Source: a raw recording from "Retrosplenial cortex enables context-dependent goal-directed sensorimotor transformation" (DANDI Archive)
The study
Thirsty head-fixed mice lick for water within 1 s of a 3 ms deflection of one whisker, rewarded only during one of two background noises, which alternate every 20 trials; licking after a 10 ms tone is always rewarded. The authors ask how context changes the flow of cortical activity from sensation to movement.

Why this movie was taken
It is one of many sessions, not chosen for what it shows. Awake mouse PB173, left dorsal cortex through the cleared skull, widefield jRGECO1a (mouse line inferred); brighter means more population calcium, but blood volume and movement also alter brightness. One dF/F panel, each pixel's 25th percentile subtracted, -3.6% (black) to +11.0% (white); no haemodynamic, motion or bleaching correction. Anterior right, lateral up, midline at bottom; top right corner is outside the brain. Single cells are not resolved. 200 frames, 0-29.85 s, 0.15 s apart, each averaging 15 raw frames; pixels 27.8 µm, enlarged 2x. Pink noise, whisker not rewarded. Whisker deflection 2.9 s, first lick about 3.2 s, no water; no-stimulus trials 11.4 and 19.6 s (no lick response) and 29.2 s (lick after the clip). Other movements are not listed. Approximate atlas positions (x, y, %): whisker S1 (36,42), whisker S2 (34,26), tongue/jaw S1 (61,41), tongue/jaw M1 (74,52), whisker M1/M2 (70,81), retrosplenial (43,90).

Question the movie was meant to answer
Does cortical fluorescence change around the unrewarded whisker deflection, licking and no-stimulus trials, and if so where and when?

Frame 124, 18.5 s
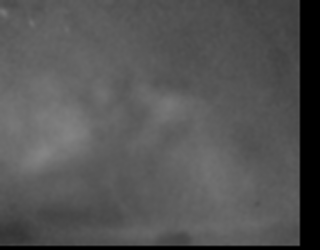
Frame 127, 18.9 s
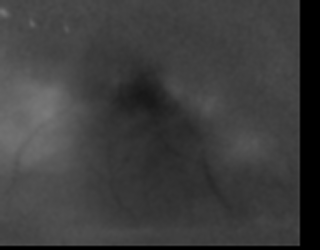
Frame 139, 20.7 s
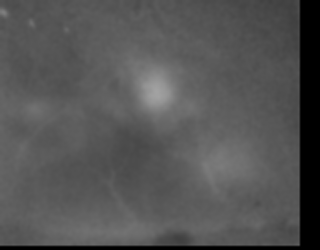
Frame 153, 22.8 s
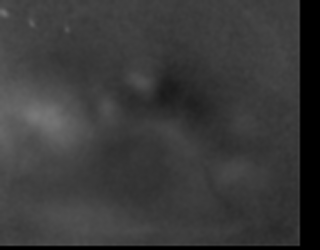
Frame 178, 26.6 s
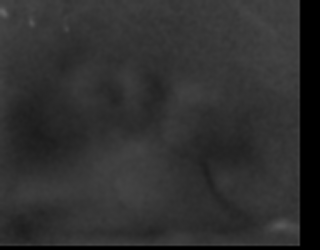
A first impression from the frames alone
Cortex switches from flares above baseline to local silences after about 18 s. Seen: before about 18 s somatosensory events are mostly bright foci (3.0, 4.2, 10.4-12.6 s). Afterwards sharply bounded dark patches of one body zone dominate (18.8, 22.1, 23.9, 25.5, 28.1, 28.9 s), some at the display floor, beside tissue near baseline. Known: in quiet mice, local state changes occur in linked somatosensory and motor areas. Inference: after the large limb bout the mouse may enter a quieter or drowsy state, with local down states inside a task session. If this recurs, the missing response at 19.6 s and the late lick trial would be state effects, not only context effects. The per-pixel 25th-percentile baseline exaggerates apparent silence, and nothing is haemodynamically corrected.

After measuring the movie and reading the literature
Patchy cortical fluctuations grow as overall brightness falls
In one 30-second clip of one mouse, cortex dims overall at about 18 seconds and patches of face and motor cortex flicker both darker and brighter, which resembles the known restless activity of quiet resting cortex more than a switch into local silences.

No pupil, face, LFP or haemodynamic channel comes with the clip, so quietness, drowsiness and silence of neurons are untested. What follows concerns one 30 s clip of one mouse, with five other movies as comparison.

The dark patches are real. Eleven measured zones are 0.4-2.4 mm2 and 1.5-3.7% below the rest of the cortex; most last under a second, with longer ones in the last 1.5 s, where the display floor clips them. They are unlikely to be image motion, as fine structure is stable, or blood, as signal falls by up to 5.9% in 0.15 s, and the one tdTomato movie shows vessels and edge glare but no such patches. Blood probably contributes to the slow decline: the vessel pattern follows the mean, r=0.95.

What changes near 18-19 s is the overall level, from 2.2% to 0.1%. Against a 4.65 s running level, dark and bright areas are close to equal afterwards, and dark share is 0.49 before and 0.47 after; injected dark patches are detected by the same test. Dark patches also occur at 6.5 and 17 s. The choice of baseline matters, and this speaks partly for the first reader: against a fixed baseline the limb flare makes 9-18 s bright-sided, and dark share then rises from 0.40 to 0.54, though not significantly (p=0.12). The per-pixel 25th-percentile baseline therefore helps produce the look of silence; averaging 15 raw frames cannot produce the patches, but hides anything faster than 0.15 s.

What grows is two-signed fluctuation in tongue/jaw S1 (SD 0.8-0.9 to 1.5), best split at 23 s rather than 18. Its correlation with tongue/jaw motor cortex barely changes, so paired patches fit standing coupling. Larger spread at lower level holds in this mouse's two clips; one other mouse is equivocal and two show the opposite. I claim no general rule.

The nearest paper opened, Shahsavarani et al. (PMC10592480), used the same indicator with haemodynamic correction and found local fluctuations in frontal, lateral somatosensory and visual cortex that grow at rest and at low arousal, with slow-wave-like activity as a proposed source. Bech, Dard et al. cite it and analyse pre-stimulus correlations, but I found no single-trial events of this kind in the passages read. What is left is at most one uncorrected example inside a task session. The ordinary account, quiet-rest fluctuation after a movement bout, is most likely (about 65%); local down states stay possible (about 15%). The idea of a missing response at 19.6 s fails: no stimulus was given, and such trials draw licks about 4% of the time in this context.

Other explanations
These can coexist. 
1. Drowsiness with local down states: about 15%. For: patches reach 0.75-1.8 s at the end; tongue/jaw S1 power at 0.56-0.89 Hz is higher after 18 s (1.4-2.7 versus 0.08-0.43); dark lean under a fixed baseline at 24-28 s. Against: equal bright excursions on the seconds scale. Untestable here: the floor hides any OFF plateau; no EEG, spikes or pupil.
2. Haemodynamics: about 10% for the fast patches, likely a substantial part of the slow drop. For: vessel pattern follows the mean, r=0.95. Against: falls of up to 5.9% in 0.15 s and quiet cortex in the one tdTomato movie.
3. Baseline or display artefact: rejected for the patches, whose spread rises after detrending; accepted for much of the apparent sign change.
4. Image motion or bleaching: under 5%. Fine-structure frame differences stay 0.070-0.072; bleaching cannot reverse.
5. Unrecorded small face movements driving the swings: about 10%. Corner brightness flickers at 25-29 s, but follows brain brightness (r=0.65) and corner texture does not rise.

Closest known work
Nearest: PMC10592480 (Shahsavarani 2023, opened). Head-fixed Thy1-jRGECO1a mice, widefield, haemodynamically corrected. At quiet rest strongly varying local activity appears, most in anterior lateral frontal, lateral somatosensory and visual cortex; frontal variance drops in locomotion and rises after it; larger fluctuations go with lower arousal; slow-wave-sleep-type activity is offered as a source. Same: indicator, areas, growth after movement. Differs: no licking task, five mice, pupil measured. Left as new: at most one example inside a task session.
PMC9722264 (Schwalm 2022, opened): persistent versus slow-wave state and state-dependent sensory responses; not a licking task.
PMC7758068 (Turner 2020, opened): head-fixed mice often sleep with open eyes, with large blood-volume rises; makes drowsiness possible.
PMC8417369 (abstract only): up/down oscillations in quiet wakefulness, removed by arousal.
PMC12632314 (abstract only): local ON/OFF periods induced optogenetically in awake mice.

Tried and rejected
Sign switch at 18 s: not found after slow trends are removed; not significant with a fixed baseline (0.40 to 0.54, p=0.12); the test detects injected dark and bright patches. Result depends on the baseline window: 9 s or longer leaves 9-18 s bright-sided. 18 s as the start of larger local spread: 23.1 s fits better. Low-resolution corner flicker as a movement gauge: dropped, it tracks brain brightness. Level-versus-spread rule across mice: not supported (PB187, PB177 opposite sign). My first draft said dark events do not increase; per second they rise to 1.7 in the last 6 s, as bright ones do (2.2 per second from 1.0 at 9-18 s).

